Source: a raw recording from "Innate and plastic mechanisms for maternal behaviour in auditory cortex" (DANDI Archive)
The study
Isolated mouse pups emit ultrasonic distress calls, and virgin females can learn to retrieve them while co-housed with a mother and litter. The authors image calcium in excitatory or inhibitory neurons of female auditory cortex during tones, pup calls and tempo-morphed calls, to ask how much of the sensitivity to calls is innate and how experience and oxytocin shape it.

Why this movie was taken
It belongs to a series on mouse NV33 (C57BL/6), a virgin female imaged at baseline, around first retrieval and, here, after 5 days of co-housing. Two-photon imaging in vivo shows inhibitory neurons with a calcium indicator (type not recorded); a cell brightens as calcium rises with firing. Prototypical calls (most common interval between syllables) and non-prototypical calls were played; sound times are not stored. One grey panel, about 0.26 s per frame, 58.62 s, from raw frames 577-810 of 1220. Running mean of 5 frames (1.3 s) and slight smoothing blur fast changes; fine flicker is photon noise. Fixed contrast; no motion or bleaching correction; scale unknown; possibly rotated or mirrored.

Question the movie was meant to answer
Does calcium in individual inhibitory neurons change while prototypical and non-prototypical calls are played after 5 days of co-housing, and in which cells?

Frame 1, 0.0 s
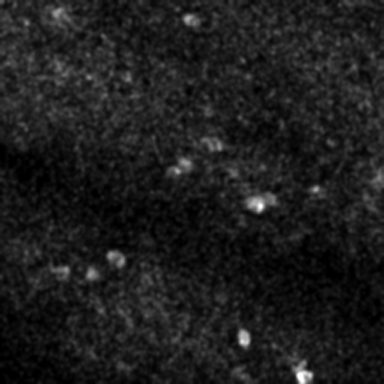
Inhibitory interneurons make up a minority of auditory cortex, and here only they carry the calcium indicator, which explains why about a dozen cell bodies lie scattered through tissue whose many excitatory neurons stay unseen. In auditory cortex generally, these GABA-releasing cells are driven by thalamic and local excitatory input and in turn limit the size, timing and tuning of their neighbours' responses. When they spike, calcium enters through voltage-gated channels and the indicator brightens, then fades over a second or so as calcium is cleared. The experiment asks whether pup calls with typical or altered syllable timing engage these cells after five days with a mother and litter, when inhibition may have been reshaped by experience.

At this moment a few somata are bright, notably one of a touching pair near the centre and one at the field's edge, while others are dim; some show a paler middle, as expected when the indicator is kept out of the nucleus. Faint haze around them probably comes from labelled dendrites and axons, and the dark band crossing the field may be the shadow of a surface vessel. One frame cannot separate recent firing from high indicator expression, so this serves as a reference, not necessarily a silent baseline.

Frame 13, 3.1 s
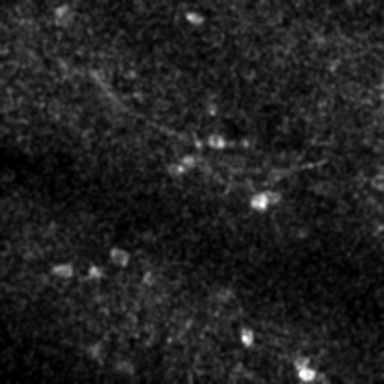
The brain has most likely shifted under the objective, bringing a slightly different depth of cortex into focus, so little here can be read as firing. The interneurons across the field move together by a fraction of a cell width, several somata change outline, and a small cell beside the bright central pair gradually fades. By the last moment, thin neurites that were not visible before come into view. One long process crosses the upper tissue, another lies above the central pair, and a beaded one appears to run through a nearby soma. They are probably dendrites or axons of labelled inhibitory cells lying in the new plane.

That soma had brightened by about 1.5-2 s, before the neurites appeared, and later looked more ring-like. A calcium rise spreading into its processes is possible, but the changes elsewhere favour movement. The brightest cells stay bright throughout, which suggests strong expression or sustained activity rather than a brief sound response.

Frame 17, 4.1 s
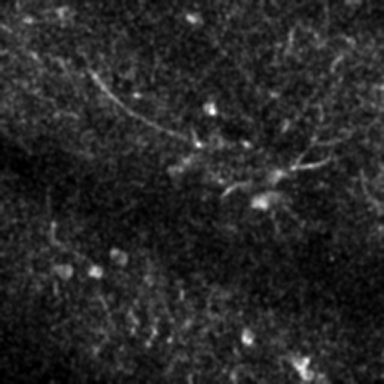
The cortex is probably still displaced under the objective, so the plane now cuts through the dendritic trees of interneurons whose somata previously filled it. Just above the central pair, a faint soma emerges with a process that forks on one side and a shorter, curved neurite on the other, which fits a multipolar interneuron. Neurites also appear at the field's edges and among the lower cells, while the long upper process sharpens.

Cells change in opposite directions: the ring-like soma almost disappears, the small cell above it brightens, and the bright cell at the lower edge gives way to a branched shape. Shared firing would not erase one soma while revealing the arbors of others. The gradual change may be an abrupt shift spread out by the 1.3 s averaging.

The spots flanking the ring-like soma persist as it fades, which weakens my earlier suggestion that calcium spread from it into them. No call response can be assigned here.

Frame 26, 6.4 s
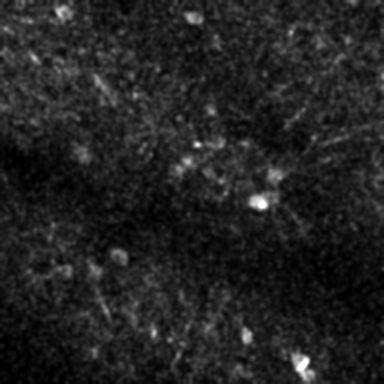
The cortex is probably drifting back toward its earlier depth, more gradually than it left, so interneuron somata refill the plane while their arbors drop out of it. The multipolar cell above the central pair shows this best. Its soma is clearest at about 5.1-5.6 s. The forked process fades nearest the soma, while a segment farther out stays visible at 6.4 s, as expected if an inclined dendrite is crossing the focal plane.

A calcium transient decaying over a second could also dim this cell. However, the long upper process shrinks to a short piece at the same time, the small cell above fades, and the ring-like soma partly returns. One of the central pair and the cell at the lower edge brighten and fill out from about 5.6 s. Added firing is possible in these two, but refocusing explains them as well, so neither can yet be called a call response.

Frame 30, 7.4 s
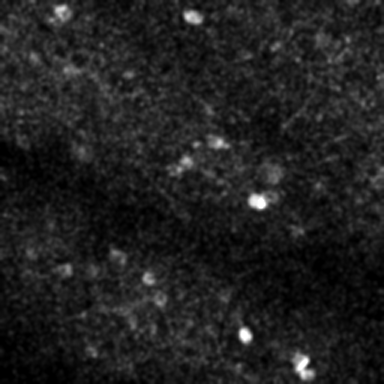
The cortex is probably still moving back through focus, so the imaged slice passes out of the interneurons' processes and into their cell bodies. The long upper process fades to a trace, and so do the neurite beneath the lower cells and the small bright spot nearby, mostly between 6.7 and 7.2 s. The multipolar soma above the central pair spreads into a pale disc, as an out-of-focus cell would.

Meanwhile two small ring-shaped somata emerge side by side in the lower tissue, faint at 7.2 s and distinct at 7.4 s. Their dim centres suggest the plane cuts through nuclei that exclude the indicator. The compact cell nearer the lower edge rounds up and brightens by about half, and the soma at the upper edge brightens too.

These four could be firing together, since interneurons often share sound-driven input, but the simultaneous loss of neurites makes refocusing the simpler explanation. Brightness that persists or decays once the plane is stable would help separate the two.

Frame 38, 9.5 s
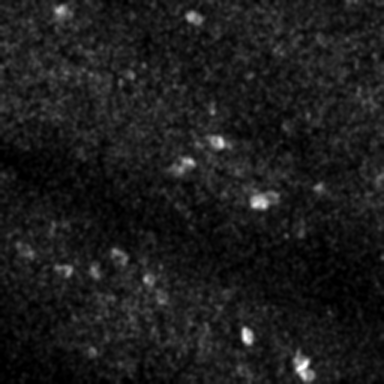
A small set of interneurons brightens together and then dims, and this could be either brief shared firing or the cortex passing through one more depth before it steadies. The upper of the two ring-shaped somata reaches about three times its earlier brightness at 8.2-8.4 s, its lower neighbour roughly doubles, a cell farther out in the group rises about threefold, and the compact lower cell and the ring-like soma above the central pair peak at nearly the same time. All fall over the next second, a pace that suits calcium clearance. The dark nucleus of the upper ring stays visible throughout, so the plane probably still cuts the middle of that cell while its signal changes.

However, a thin neurite crossing the dark band and an oblique process beside the rings are clearest at 8.2-8.4 s and almost lost by 9.2 s. The multipolar cell's pale disc disappears as well, while the dimmer partner in the central pair sharpens into a ring. Calcium could light those neurites too, but movement explains the whole sequence more simply. No call response can be assigned.

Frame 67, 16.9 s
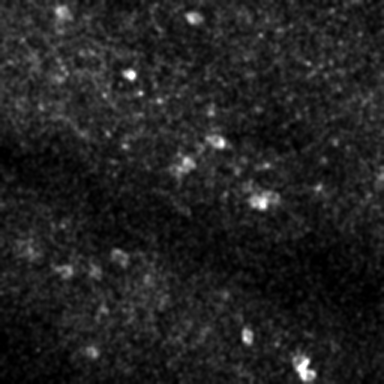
Most interneurons were quiet or steadily active from about 10.8 to 15.6 s, with no arbors crossing the plane, so brightness is easier to read as calcium here. The ring-like soma above the central pair gradually dims until about 14.3 s while staying in place. Falling activity could let its calcium drop this way, though it also blurs, so a slight focus drift is not excluded. The cells at the upper edge change little, but the two touching lobes at the lower edge trade brightness: the upper falls by about a third until 15.1 s, while the lower rises by about a third and peaks near 14.3 s. Separate activity in two cells is possible, but a slow tilt or drift through the pair would look the same.

By 16.9 s the pattern breaks abruptly. Many puncta and short neurite pieces appear across the upper tissue, a compact, barely visible body there becomes about three times brighter, and the ring-like soma recovers. A burst of shared input, from sound or arousal, could raise calcium in somata and neurites together. However, cells at the far side of the lower group blur and the compact lower cell does not respond, so a new shift in depth is at least as likely. The bright body is the best candidate for firing, pending its decay.

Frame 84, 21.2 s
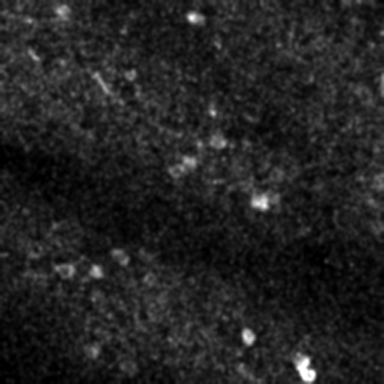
One interneuron now gives a hint of firing, though it does not act alone. The ring-like soma above the central pair dims until about 18.4-18.9 s, brightens by half to a peak near 20.0 s, then falls by 21.2 s. At its onset it stays in place, the pair of somata beside it changes little and no neurites emerge, so a brief calcium transient is plausible. But its outline also becomes a clearer ring, and at the lower edge one lobe of the touching pair nearly doubles by 20.5 s as the other dims by about a quarter. Opposite changes within that pair suggest that the plane is already moving.

The bright upper body fades over about 1-2 s, a pace that suits calcium clearance after a burst. But the surrounding puncta disappear with it, so the plane may simply have moved back. Its faint ring at 21.2 s suggests that it is a small soma.

From 20.5 s, the cortex probably shifts in depth again: the long upper process returns, and by 21.2 s the lower somata sharpen as the ring-like one blurs. That makes the whole transient uncertain, and without sound times neither candidate can be tied to a call.

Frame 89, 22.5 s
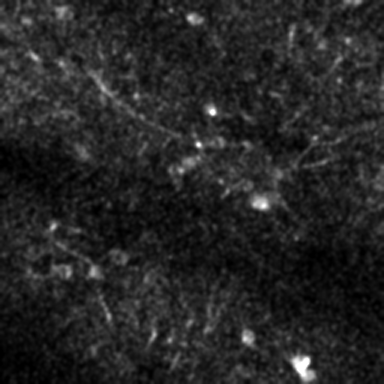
The cortex has most likely returned to nearly the depth it reached around 4-5 s, because the same interneuron arbors come back in the same places. The long upper process lengthens from 21.5 s until it reaches the bright spot beside the ring-like soma. The multipolar cell's fork reappears above the central pair, with one branch visible at 21.8 s and the other clear by 22.3 s. Neurites then emerge among and below the lower somata.

The small cell above the ring-like soma brightens while that soma shrinks and dims, and the cell at the lower edge again becomes branched, all repeating the earlier pattern. Shared input could fire these cells together twice, but repeated tissue displacement better explains opposite changes. The ring-like soma's decline therefore cannot be read as calcium clearance.

Breathing is probably too fast for this; a postural movement or bout of activity is more plausible. If calls provoke such movement, it could mimic a response.

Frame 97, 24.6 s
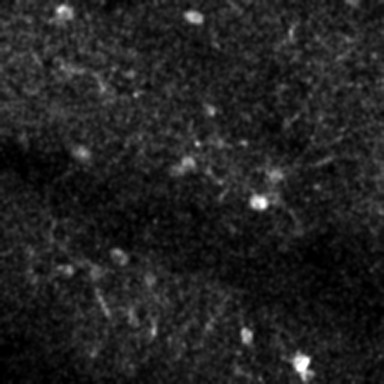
The cortex is probably easing back from its displaced depth, so the plane sweeps from the interneurons' arbors into their cell bodies in the same order as around 4-6 s. The long upper process breaks up first, leaving a short piece by 23.3-23.6 s. Meanwhile the multipolar cell above the central pair gains a distinct soma, clearest at about 23.6-24.3 s. Its fork then fades, leaving mainly an outer segment of the lower branch by 24.6 s, and the small cell above the ring-like soma dims. A thin upright process near the lower cells comes and goes around 23.3-24.3 s.

Calcium rising in the multipolar cell's soma after its dendrites is conceivable, but the repeated sequence favours an inclined arbor crossing focus. A soma at the upper edge and another beside the dark band brighten gradually without fading by 24.6 s. They could be firing, but their rise tracks the refocusing, so it is weak evidence of a response.

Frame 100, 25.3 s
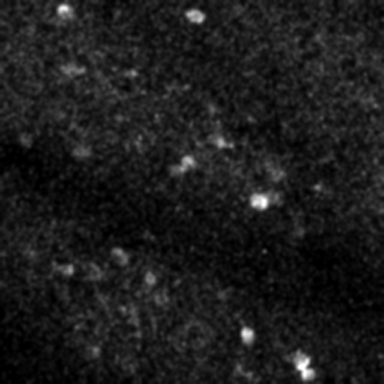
The cortex is probably completing its return from the displaced depth, so the interneurons' arbors leave the plane and cell bodies replace them. The outer branch of the multipolar cell, its curved neurite and the oblique process among the lower cells all fade mostly between 24.8 and 25.1 s, and the multipolar soma pales to a disc, as around 7 s. Meanwhile the ring-like soma regains a compact body with a short extension, while the small cell above it and the bright spot on one flank dim.

The soma beside the dark band, which I had left as a possible firing cell, also fades over these 0.7 s. Calcium clearance could do this, but its loss alongside the neurites favours focus. At the lower edge, a second compact lobe brightens against the branched cell, so this may be two touching somata or one soma with a thick process. The central pair's bright partner stays steady, giving no sign of a shared calcium response.

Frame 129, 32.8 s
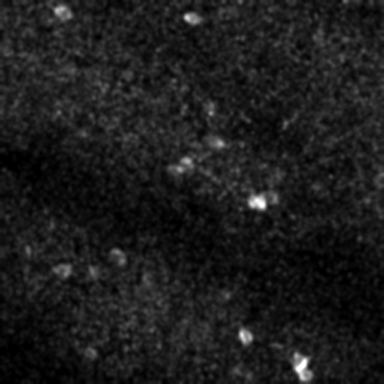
Most interneurons are again quiet or steadily active, with the cortex much stiller than during the displacement. The ring-like soma above the central pair is the exception: it fills out and brightens by 26.6 s, is still bright at 27.9 s, then is much dimmer by 29.2 s and stays low through 31.5 s. The two cell pairs nearest it hold nearly steady and no arbor sweeps through, so a calcium transient from a burst of firing is plausible, as at 19.7-20.5 s. However, it begins as the multipolar cell's pale disc finishes fading and the lower somata soften around 29.2 s, so a focus change could shape both its rise and its fall.

The lower lobe at the field's edge dims over a similar period while its upper neighbour stays bright, supporting two touching somata but not proving shared firing. By 32.8 s a short neurite and fine puncta emerge in the upper tissue, possibly the start of another shift. No response can be tied to a call.

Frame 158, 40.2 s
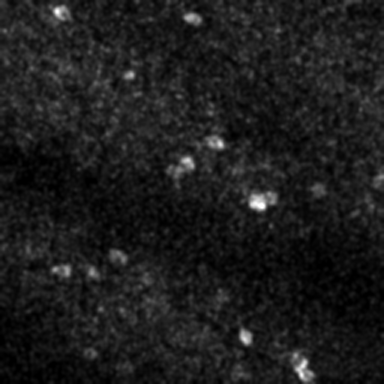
Before any clear displacement, several interneurons in the upper tissue brighten together. Both somata at the upper edge and the upper cell of the touching pair beside the ring-like one rise from about 34.6 s to 35.6-37.1 s, the steepest by about half before it falls back by 37.6 s. The central pair's bright partner and the compact lower cell barely change. Shared excitatory input would fit, but lobes at the lower edge dim and a short curved neurite appears beside one upper soma, so a slight focus change could also do this.

The cortex probably makes another depth shift near 38.9 s. The small upper soma, a firing candidate at 16.9 s, is faint at 34.0 s, a pale disc by 37.6 s, compact and bright at 38.9 s, and fades partly by 40.2 s. Puncta again appear around it, the central pair's dimmer partner sharpens and the lower-edge cell breaks into patches. This repeat of the 16.9 s pattern weakens the case for firing there.

The ring-like soma above the central pair stays low through 36.3 s and is brighter and more compact at 40.2 s. Its recovery could include calcium entry, but the small cell above it nearly disappears and a soma beyond the central pair emerges, favouring refocusing. The short neurite at 32.8 s soon vanished, so it did not begin a full return of the arbors. No call response can be assigned.

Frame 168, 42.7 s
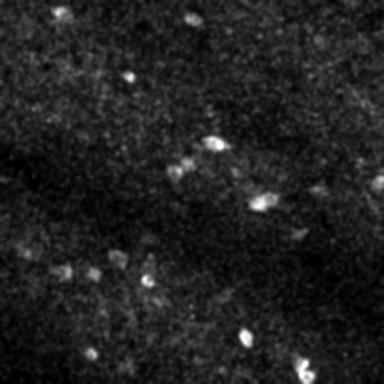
A group of interneurons brightens near the end of this interval, largely the group that rose together near 8.2 s. One is the same small ring-shaped soma in the lower tissue. Its ring is faintly visible by 41.5 s and stays pale through 42.2 s, so the plane already cuts through its indicator-free nucleus. By 42.7 s it is nearly three times brighter in the same place, still with a dim centre. A calcium rise from a burst of spikes would fit this better than a soma newly entering focus.

The ring-like soma above the central pair, the compact lower cell, a cell farther out in the lower group and the dimmer cell of the pair beside the ring-like one rise with it. Shared excitatory input is therefore possible, while the central pair's bright partner does not join them.

However, the cortex is probably shifting again from about 41.5-42.0 s: oblique neurites emerge at the field's side, the ring-like soma's dim centre fills in, and an elongated fragment beyond the central pair, also present near 8.2 s, reappears. The same cells returning with the same fragment could mean that one depth is being revisited, rather than one circuit being driven twice. The small upper soma's rise from 42.0 s accompanies that shift. No call can be assigned.

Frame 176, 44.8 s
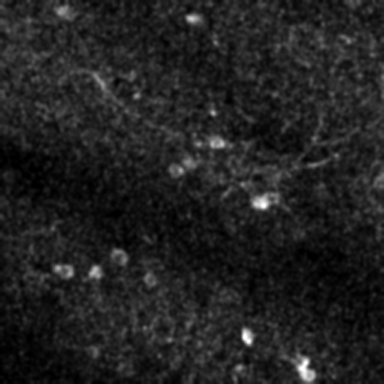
The group of interneurons reaches its brightest point and then dims, just before the arbors return. At about 43.3 s the ring-like soma above the central pair is brighter than at any earlier time, about three times its quiet level, with its dark nucleus visible again. The small ring-shaped soma in the lower tissue peaks with it, its lower neighbour appears faintly, and the dimmer cell of the touching pair shows a clear ring. The lower ring stays bright until 43.8 s, dims at 44.0 s and is a faint ring in the same place by 44.5 s. Its nucleus remains visible throughout, so calcium rising and then being cleared is plausible in these cells. However, the averaging can turn a very brief displacement into a plateau of about this length.

From 44.0 to 44.5 s the cortex probably shifts to the depth seen around 4 and 22 s. The long upper process returns, along with the multipolar cell's fork beyond the central pair and its shorter neurite. The ring-like soma shrinks and dims as the small cell above it brightens, and other lower somata sharpen into rings. A third recurrence strengthens the displacement explanation.

The ring-like soma also brightened shortly before the arbors appeared near 2.6 and 20 s. Activity tied to an animal's movement could precede the displacement this way, but so could the plane passing through the cell as it begins to move. No call response can be assigned.

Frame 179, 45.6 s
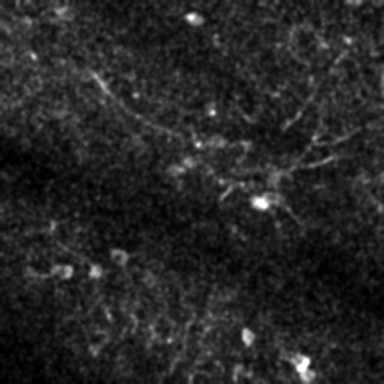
The cortex is probably moving further into the displaced depth, so the plane now cuts along the multipolar interneuron's dendritic tree and into its soma. Its cell body appears as a pale patch at 45.1-45.3 s, and both branches of the fork can be traced to it by 45.6 s. This supports my reading of one cell with spreading dendrites, which would let it gather input from a wide patch of cortex. A separate neurite beyond the fork grows clearer from 45.1 s without visibly joining that soma, so it may belong to another interneuron.

The long upper process becomes continuous up to the bright spot flanking the ring-like soma, while that soma dims steadily. At the lower edge, one lobe of the touching pair brightens as the other dims. Shared firing would not produce such opposite changes. The faint ring-shaped soma in the lower tissue, probably the recent firing candidate, is now almost lost, so focus may have contributed to its earlier decay too.

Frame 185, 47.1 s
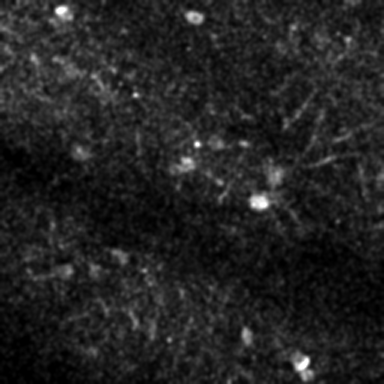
The cortex is probably easing back from its displaced depth, repeating the return at about 23-24.6 s. The long upper process loses its thin far stretch by about 46.6-46.8 s, leaving a short piece, and the small cell above the ring-like soma loses nearly half its brightness. Meanwhile the multipolar cell's soma becomes distinct from about 46.3 s. Its fork then drops out at the branch point, leaving outer segments by 47.1 s, as expected for an inclined dendritic tree crossing focus.

A soma beside the dark band emerges from about 45.8 s and levels off by 46.6 s, while one at the upper edge doubles in brightness. The same two rose at this stage of the earlier return, which weakens the case for independent firing. Movement does activate some interneurons in auditory cortex, notably those expressing VIP (PMC6751373), so movement-linked calcium is not excluded. The ring-like soma regains a clearer outline for a moment but stays dim, and the lower ring-shaped cells blur, again favouring refocusing over a shared call response.

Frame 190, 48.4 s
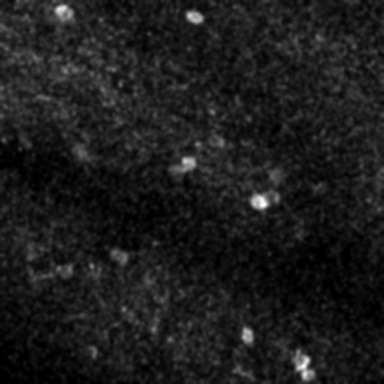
The cortex is probably completing its third return from the displaced depth, so the plane leaves the multipolar interneuron's dendrites and passes into neighbouring cell bodies. Both branches of its fork fade mostly between 47.4 and 47.9 s, and the shorter curved neurite follows by about 48.1 s. Its thicker soma outlasts them as a pale disc, as expected for a cell sliding out of focus.

The dimmer partner of the central pair emerges from about 47.6 s and becomes a small ring with a dim centre by 48.4 s, while its bright neighbour stays steady. Its overall brightness hardly changes, so the appearance of its nucleus marks refocusing rather than firing. The small cell above the ring-like soma has already reached its resting level and stays there, having dimmed in step with the vanishing arbors. At the lower edge the brighter lobe fades by about a fifth while the other changes little. The ring-like soma keeps dimming slowly, so no interneuron here shows a rise that could be called a response.

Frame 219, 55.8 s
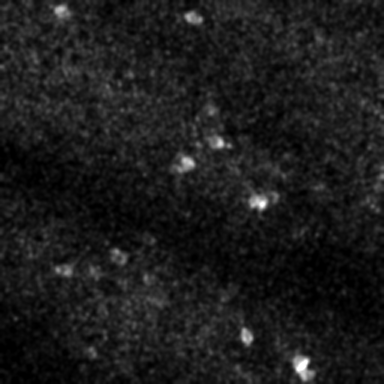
The interneurons pass through a calmer stretch, then two neighbours brighten together. As the cortex finishes its return, the multipolar cell's pale soma and the neurite beside the lower cells are lost by 49.7 s. Most somata then change slowly until about 52 s. The touching somata beside the ring-like cell dim gradually until 53-54.5 s, which could reflect falling activity or slow focus drift.

By 55.8 s the ring-like soma and the brighter of those touching cells are both clearly stronger. Shared excitatory input could fire them together, since the lower group does not join in. However, puncta flank the ring-like soma at 53.2 s, a short neurite appears in the upper tissue at 54.5 s, and the small cell above turns from a compact spot into a paler disc as they rise. The central pair's bright partner also looks more divided. A smaller depth shift is therefore at least as likely, and no call response can be assigned.

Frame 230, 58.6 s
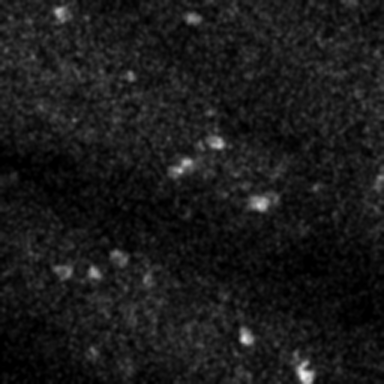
The cortex is probably drifting through one more, smaller depth shift, because neighbouring interneurons change in opposite directions. The ring-like soma above the central pair brightens and fills out until 57.3-57.6 s, then dims by 58.6 s. That pace would suit a burst of firing followed by calcium clearance, but the small cell above it shrinks to a spot, and puncta and a short neurite come and go nearby at 57.3-58.1 s.

In the touching pair beside it, the brighter soma dims from the start while its partner sharpens, which weakens my last suggestion of input shared with the ring-like cell. The lobes at the lower edge also trade brightness. One lower soma gains a compact outline from 56.3 s and stays bright to the end. It could be firing, though its sharpening favours focus.

This stretch therefore leaves a few candidate calcium transients, but none can be separated cleanly from movement or assigned to either call type without sound times.

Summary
Inhibitory interneurons, the only labelled cells, restrain and shape auditory cortex responses. Their spikes admit calcium, so firing should brighten a soma, which then fades as calcium is cleared. Here more than a dozen somata keep their places for 58.6 s, and much of their visible change probably comes from cortex moving through focus.

Three times, near 3-5, 21-22.5 and 44-46 s, the plane reaches similar neurites, including a multipolar interneuron's forked arbor. It then returns through cell bodies over several seconds. Smaller shifts probably occur near 16.9, 38.9, 41.5-43.8 and 53-58 s. Between them, at about 10.8-15.6, 29-34 and 49.7-52 s, most cells are quiet or steadily active.

Some cells may fire. The ring-like soma above the central pair brightens repeatedly, most of all near 43.3 s, when it reaches about three times its quiet level. Near 8.2 and 43.3 s it peaks with a small ring-shaped soma, a compact cell and others in the lower tissue. The central pair's brighter cell stays bright throughout, though it varies nearly twofold, which fits strong expression or sustained activity.

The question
The movie does not answer whether these cells respond to prototypical or non-prototypical calls, because no sound times link brightness to playback. It only weakly supports calcium changes in individual cells. The best candidates are the group near 8.2 and 43.3 s, because the small lower soma rises about threefold while its dark nucleus stays in view, and the ring-like soma at 26.6-27.9 s. Each overlaps possible focus changes: neurites or the same elongated fragment come and go with the group. The ring-like soma's rise near 20 s is weaker evidence, since one lobe of the pair at the lower edge brightens as the other dims. Frames near 4-5, 22.5 and 44.8-45.6 s show the problem most plainly: arbors appear while neighbouring somata change in opposite directions. Nor can an absence of responses be claimed, since movement and the 1.3 s averaging could hide brief transients. An effect of co-housing needs the earlier sessions.

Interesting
1. The large displacements recur about 18-23 s apart. Another recording of this field, made during prototypical calls at the same stage, shows the same arbors at about 14-17 s and weaker returns near 32 and 36 s, so the displacement is not peculiar to this recording and is not clearly periodic. Mice make whole-body twitches both spontaneously and to tones (PMC13326863), so calls could provoke the movement. Sound times, body video and the full recording would test this.

2. The same lower group brightens together at 8.2 and 43.3 s here, and again in the other recording, near 18 s as the arbors leave and near 41 s. Either the plane overshoots to one particular depth, or these interneurons share an input linked to movement or sound. The ring-like soma also brightens just before the arbors appear near 2.6, 20 and 43.3 s. A calcium-insensitive second fluorophore or fast volume imaging would separate focus from firing.

3. A few cells, notably the central pair's brighter one and the compact lower cell, stay bright and often lack a clear dark nucleus. They may overexpress indicator, hold high calcium or simply be cut off-centre; I cannot choose between these. A depth stack and targeted electrical recording would help.

